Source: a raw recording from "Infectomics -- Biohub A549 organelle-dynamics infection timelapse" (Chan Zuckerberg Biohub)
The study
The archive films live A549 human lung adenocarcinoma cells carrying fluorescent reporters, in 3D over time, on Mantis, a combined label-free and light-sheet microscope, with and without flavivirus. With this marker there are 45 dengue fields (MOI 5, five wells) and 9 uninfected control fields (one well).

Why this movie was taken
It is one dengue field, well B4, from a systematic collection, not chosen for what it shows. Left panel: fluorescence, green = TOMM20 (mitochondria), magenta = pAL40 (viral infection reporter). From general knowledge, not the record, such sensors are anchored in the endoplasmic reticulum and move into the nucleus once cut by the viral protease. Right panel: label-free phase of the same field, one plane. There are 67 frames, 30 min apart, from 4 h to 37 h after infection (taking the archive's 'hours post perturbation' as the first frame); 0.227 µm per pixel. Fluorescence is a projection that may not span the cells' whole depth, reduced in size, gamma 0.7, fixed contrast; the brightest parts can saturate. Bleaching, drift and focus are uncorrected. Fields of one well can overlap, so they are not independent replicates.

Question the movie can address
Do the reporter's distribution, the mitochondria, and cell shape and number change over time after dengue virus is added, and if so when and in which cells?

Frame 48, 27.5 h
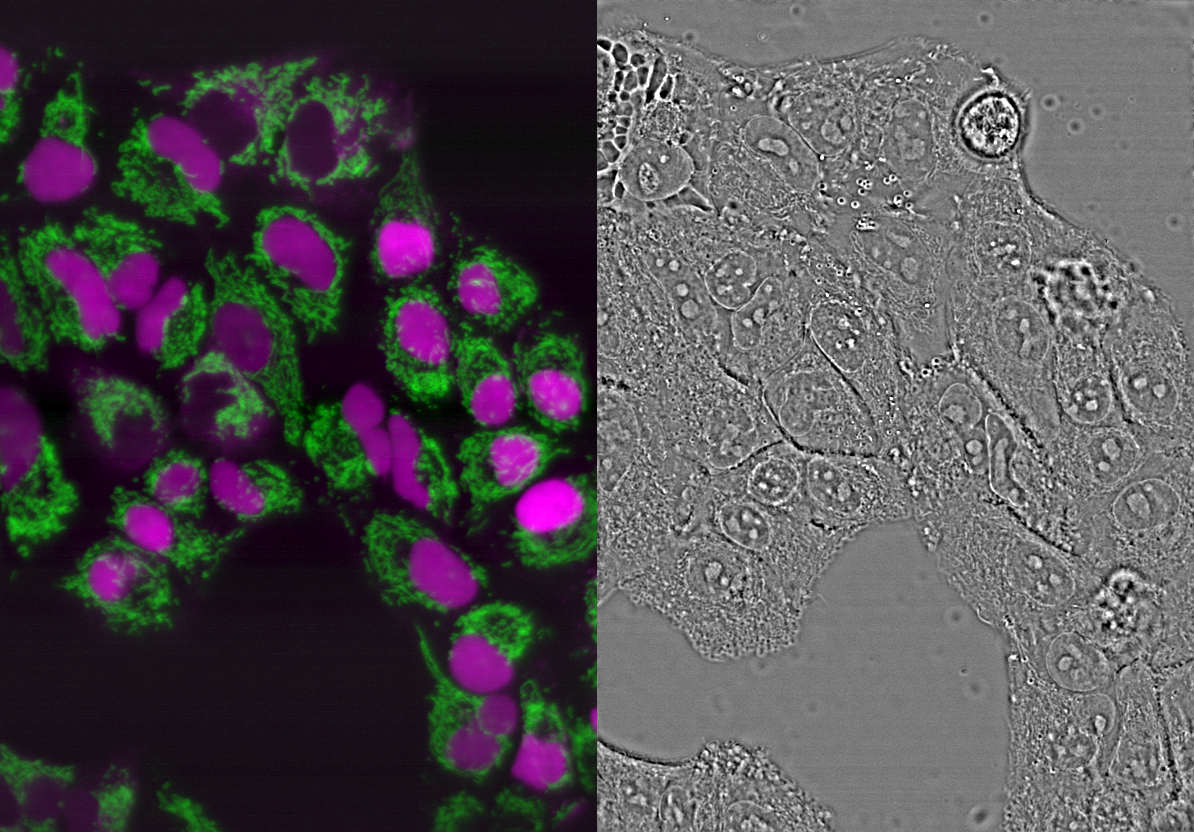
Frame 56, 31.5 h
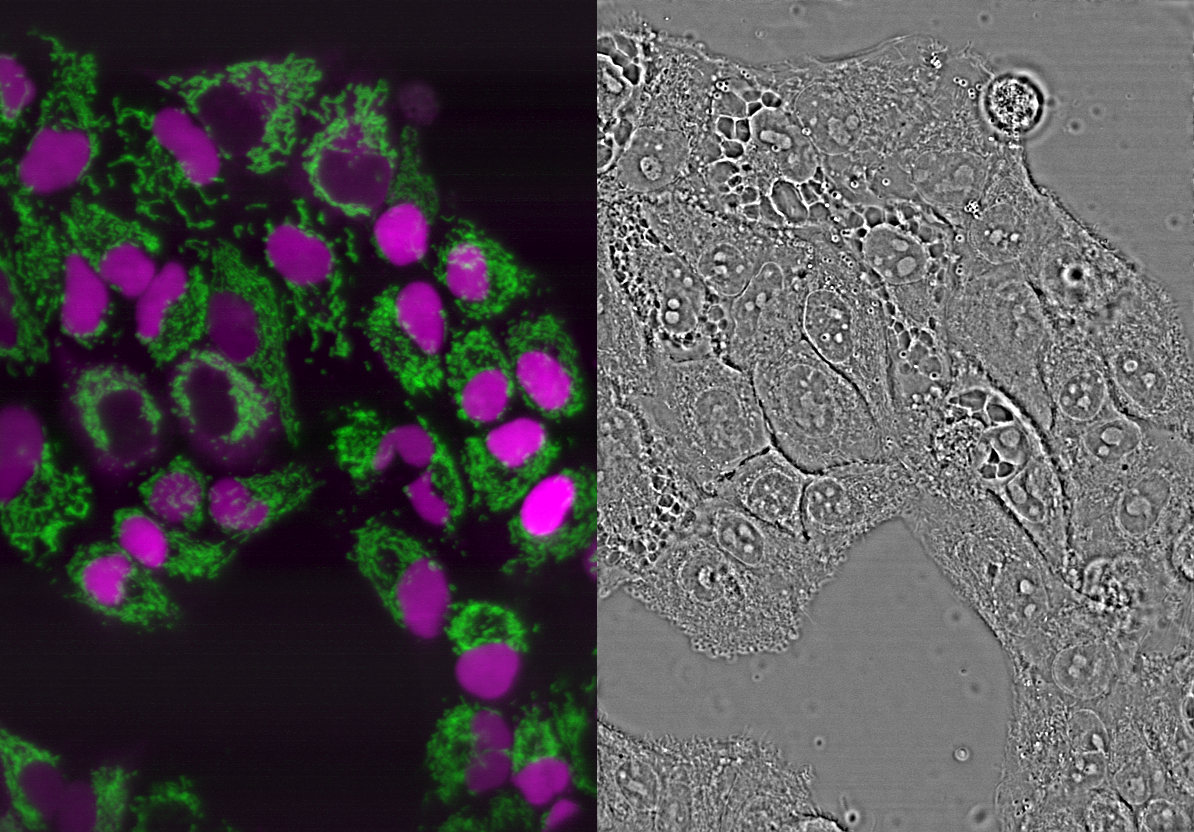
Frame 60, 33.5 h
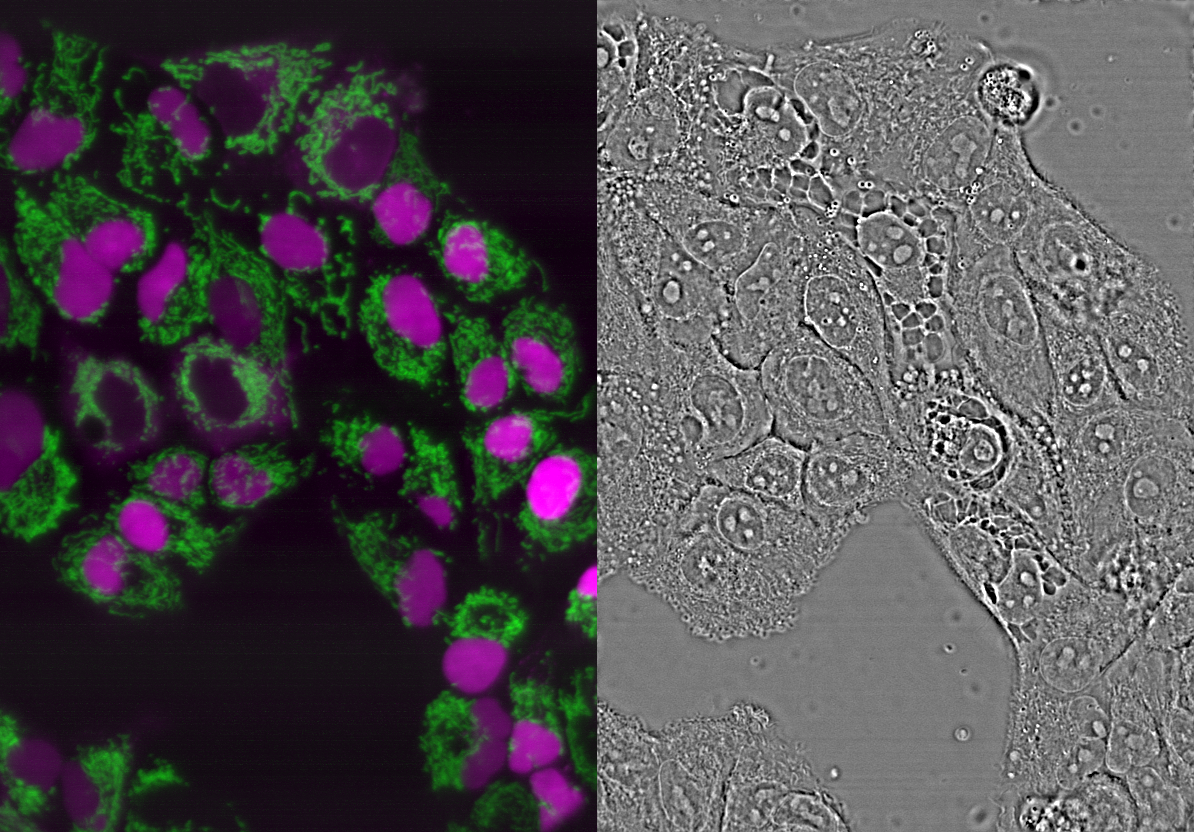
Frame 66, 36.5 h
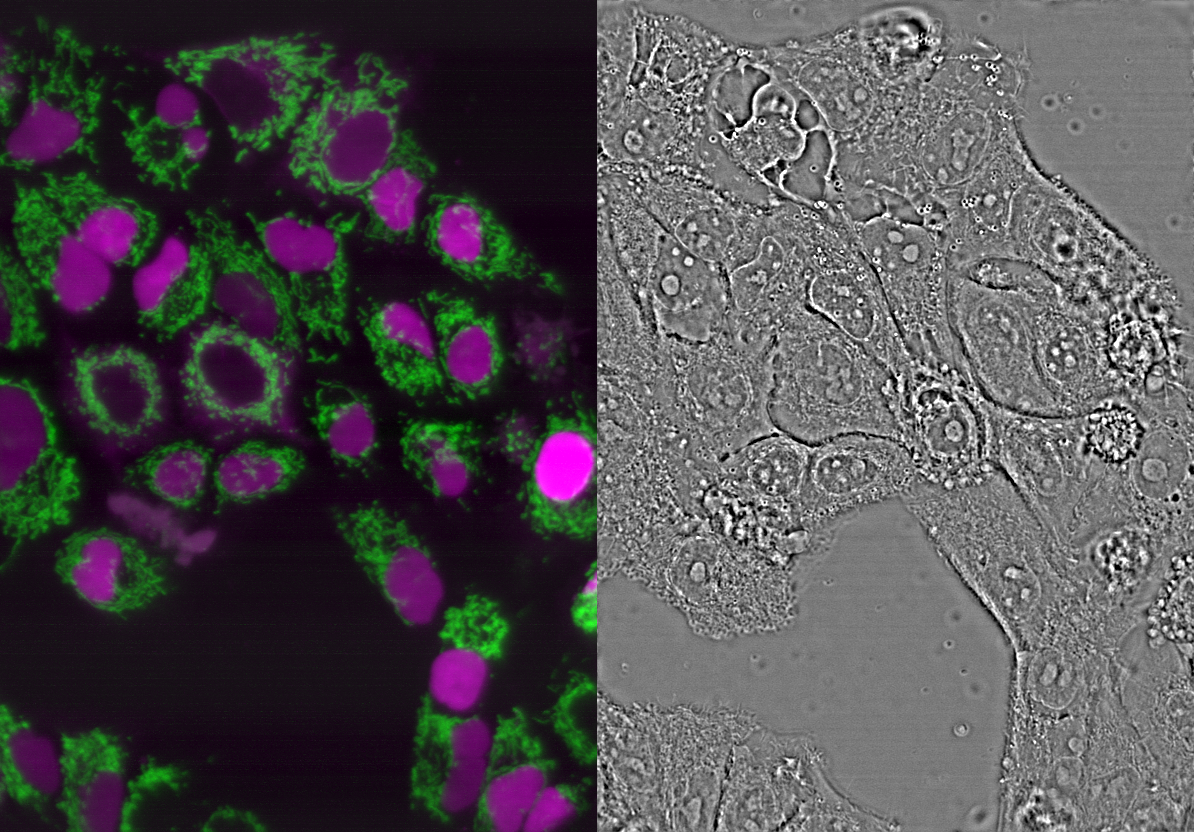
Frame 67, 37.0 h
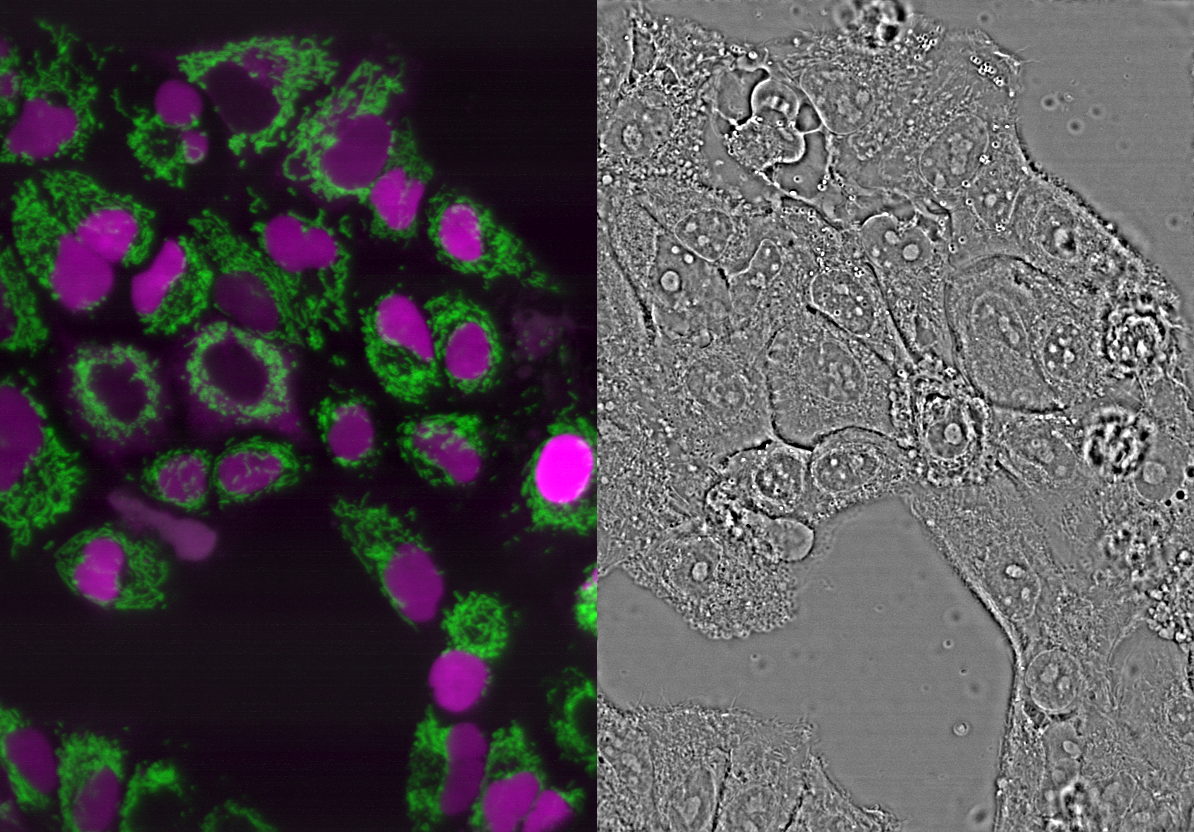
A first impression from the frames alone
The V-pair's crescent 'vacuole' may be a transient cell-in-cell (entosis-like) arrangement. Seen: vacuoles appear at about 28.5-29 h. One nucleus then curls and rounds out by 32.5-33 h, with a mitochondrial cluster at its side, inside a crescent-shaped clear space. The partner's nucleus is pushed into a small wedge at the rim. From 33 to 36.5 h phase shows roughly concentric outlines, and at 37 h a broad nucleus returns next to the rounded one. The notes read this as vacuolation with compression. Established: in entosis a rounded inner cell sits in a large vacuole and the host nucleus becomes a crescent, and inner cells can escape. Inference: one sister may have partly invaded or been wrapped by the other and then begun to separate. Plain vacuole fusion in two overlapping cells remains at least as likely.

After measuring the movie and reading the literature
Crescent vacuole in one cell mimics cell-in-cell
In one pair of sister cells in a dengue-treated culture, fluid-looking bubbles gather into a crescent beside one cell's nucleus while the neighbour's nucleus is squeezed, which looks like one cell inside another but more probably is vacuoles within a single cell that then shrink.

The decisive test, z-slices or a membrane label, cannot be run here, and the one quantitative test of wrapping was not robust to its threshold. The first reader's description holds in this one pair; the cell-in-cell reading is not supported, though not excluded.

Two reporter-positive sisters, born at about 13 h, lie with nuclei side by side. At 28.5 h separate vacuoles appear round the left nucleus: above, below, in the notch of its bilobed profile and round its mitochondria. They enlarge and partly fuse. By 32.5-33.5 h they form a septated crescent facing the sister, and the left nucleus has unfolded to a round profile (solidity about 0.85 to 0.94-0.97). The sister's projected nuclear area falls from 85 to 30 µm², then regains 79 µm² at 37 h as the crescent thins.

Entosis should start with a rounded cell entering a single space. Here the vacuoles start many and scattered around the cell that would have to be the inner one. The sister's mitochondria span at most 110° about the round nucleus. That is weak evidence: at the stricter threshold an apparently nested pair in A4 scored no higher in some frames, and a host rim may hold no mitochondria. At 36.5 h a thread from the left cell's mitochondria seems to arch outside the last vacuole, in one frame of a projection. Projection overlap could by itself create an impression of nesting, and the crescent's ownership at the interface cannot be proved in one phase plane.

Single cells give similar pictures. Three neighbours examined in this field form perinuclear vacuoles without a nested partner. In A4 a lone cell builds a concentric ring at about 31.5-34.5 h and has lost it by 37 h; it carries almost no fluorescence, so its infection state is unknown. Of 8 vacuolated cells followed by eye, 6 cleared or shrank at some time and 2 enlarged.

Vacuolated cells occur in 3 of 3 other dengue fields and were not seen at this size in 2 control fields, but those controls share one well, frames were sampled by eye, and the automatic detector failed, with control counts as high as dengue. A link to dengue is therefore untested.

Flavivirus vacuolation is known; the nearest paper opened describes it in Zika-infected myoblasts (PMC7508361). I found no report of dengue-linked entosis and no paper for this dataset. What remains new is small: a live view, in two cells, of vacuoles gathering into a nucleus-hugging crescent and shrinking. I put intracellular vacuoles at 78%, trapped cleft fluid at 10% and partial enclosure at 10%.

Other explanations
(a) Transient entosis or wrapping of one sister by the other, then separation: about 10%. For: round nucleus, wedge-shaped partner nucleus, concentric outlines f63-66, later separation; entosis in adherent cells and inner-cell escape are established. The mitochondrial-coverage test does not exclude it: a host rim can lack mitochondria, and at threshold 75 the apparently nested A4 pair (65-80° at f58-62, 105° at f63-65) overlaps the V-pair (up to 90°). Against: scattered multi-vacuole start around the would-be inner cell's nucleus, septated crescent, no rounding or invasion step seen, thread outside the vacuole at f66. (b) Fluid trapped in the cleft BETWEEN the cells, or vacuoles partly in the partner's thin margin: about 10%. For: from f58 the crescent lies at the interface, and the upper row of vacuoles runs along a shared edge whose owner cannot be assigned. Against: the first vacuoles in the nuclear notch and round the left mitochondria. (c) Imaging artefact: about 1% for the vacuoles; overlap in projection could however produce apparent nesting. (d) A dying cell: about 1% within the filmed time; the nucleus stays smooth and mitochondria remain. Later fate is not filmed.

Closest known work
Nearest opened: PMC7508361, Zika-infected human myoblasts with paraptosis-like vacuolation and ER changes by EM; it cites Monel et al. 2017 for massive vacuolation in Zika-infected cells. Same: large cytoplasmic vacuoles in flavivirus-exposed cells. Differs: Zika, muscle cells, EM endpoints; the passages read do not describe crescents or shrinkage. PMC5470047 (Monel; tried, not in the open collection). PMC9555206 (opened): vacuoles in 88% of Zika-positive neural progenitors; other virus and cell. PMC4018392 (not opened, abstract): tick-borne encephalitis virus, vacuolation with rough-ER dilatation in Caco-2. PMC8121593 (not opened, abstract): dengue-associated vacuolation in blood monocytes. PMC9267113 (not opened): drug-induced vacuolation (methuosis) in A549. PMC9102690 (opened): entosis review; the host vacuole deforms the host's organelles including the nucleus, 12-18% of inner cells are released. PMC5505699 (passages opened): entosis in adherent cells via mitosis. Searches for flavivirus or viral entosis found no matching report. Left as new: only the live sequence of vacuoles gathering into a nucleus-hugging crescent and shrinking, in 2 cells (left sister; A4 ring cell, infection state unknown).

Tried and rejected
An automatic vacuole detector (dark, bright-rimmed patches) on six movies missed most obvious vacuoles, fired on nuclei and granules, and gave control counts as high as or higher than dengue (for example up to 43 in a control frame); it failed its own positive case, so its counts are not used in either direction. Absence in controls rests on looking at sampled frames. Angular coverage used the A4 nested pair as an intended positive control: 120-150° at f58-60 with threshold 60, but 65-80° with threshold 75, against 110° and 90° maxima in the V-pair; at f60 with threshold 75 the V-pair is HIGHER (90° against 65°). In A4 f50, f54 and f67 the script picked wrong nuclei and in f62 at threshold 60 the two mitochondrial sets merged. The test does not discriminate. Entries of a check for f30-50 merge both nuclei and were not used as single-nucleus areas.

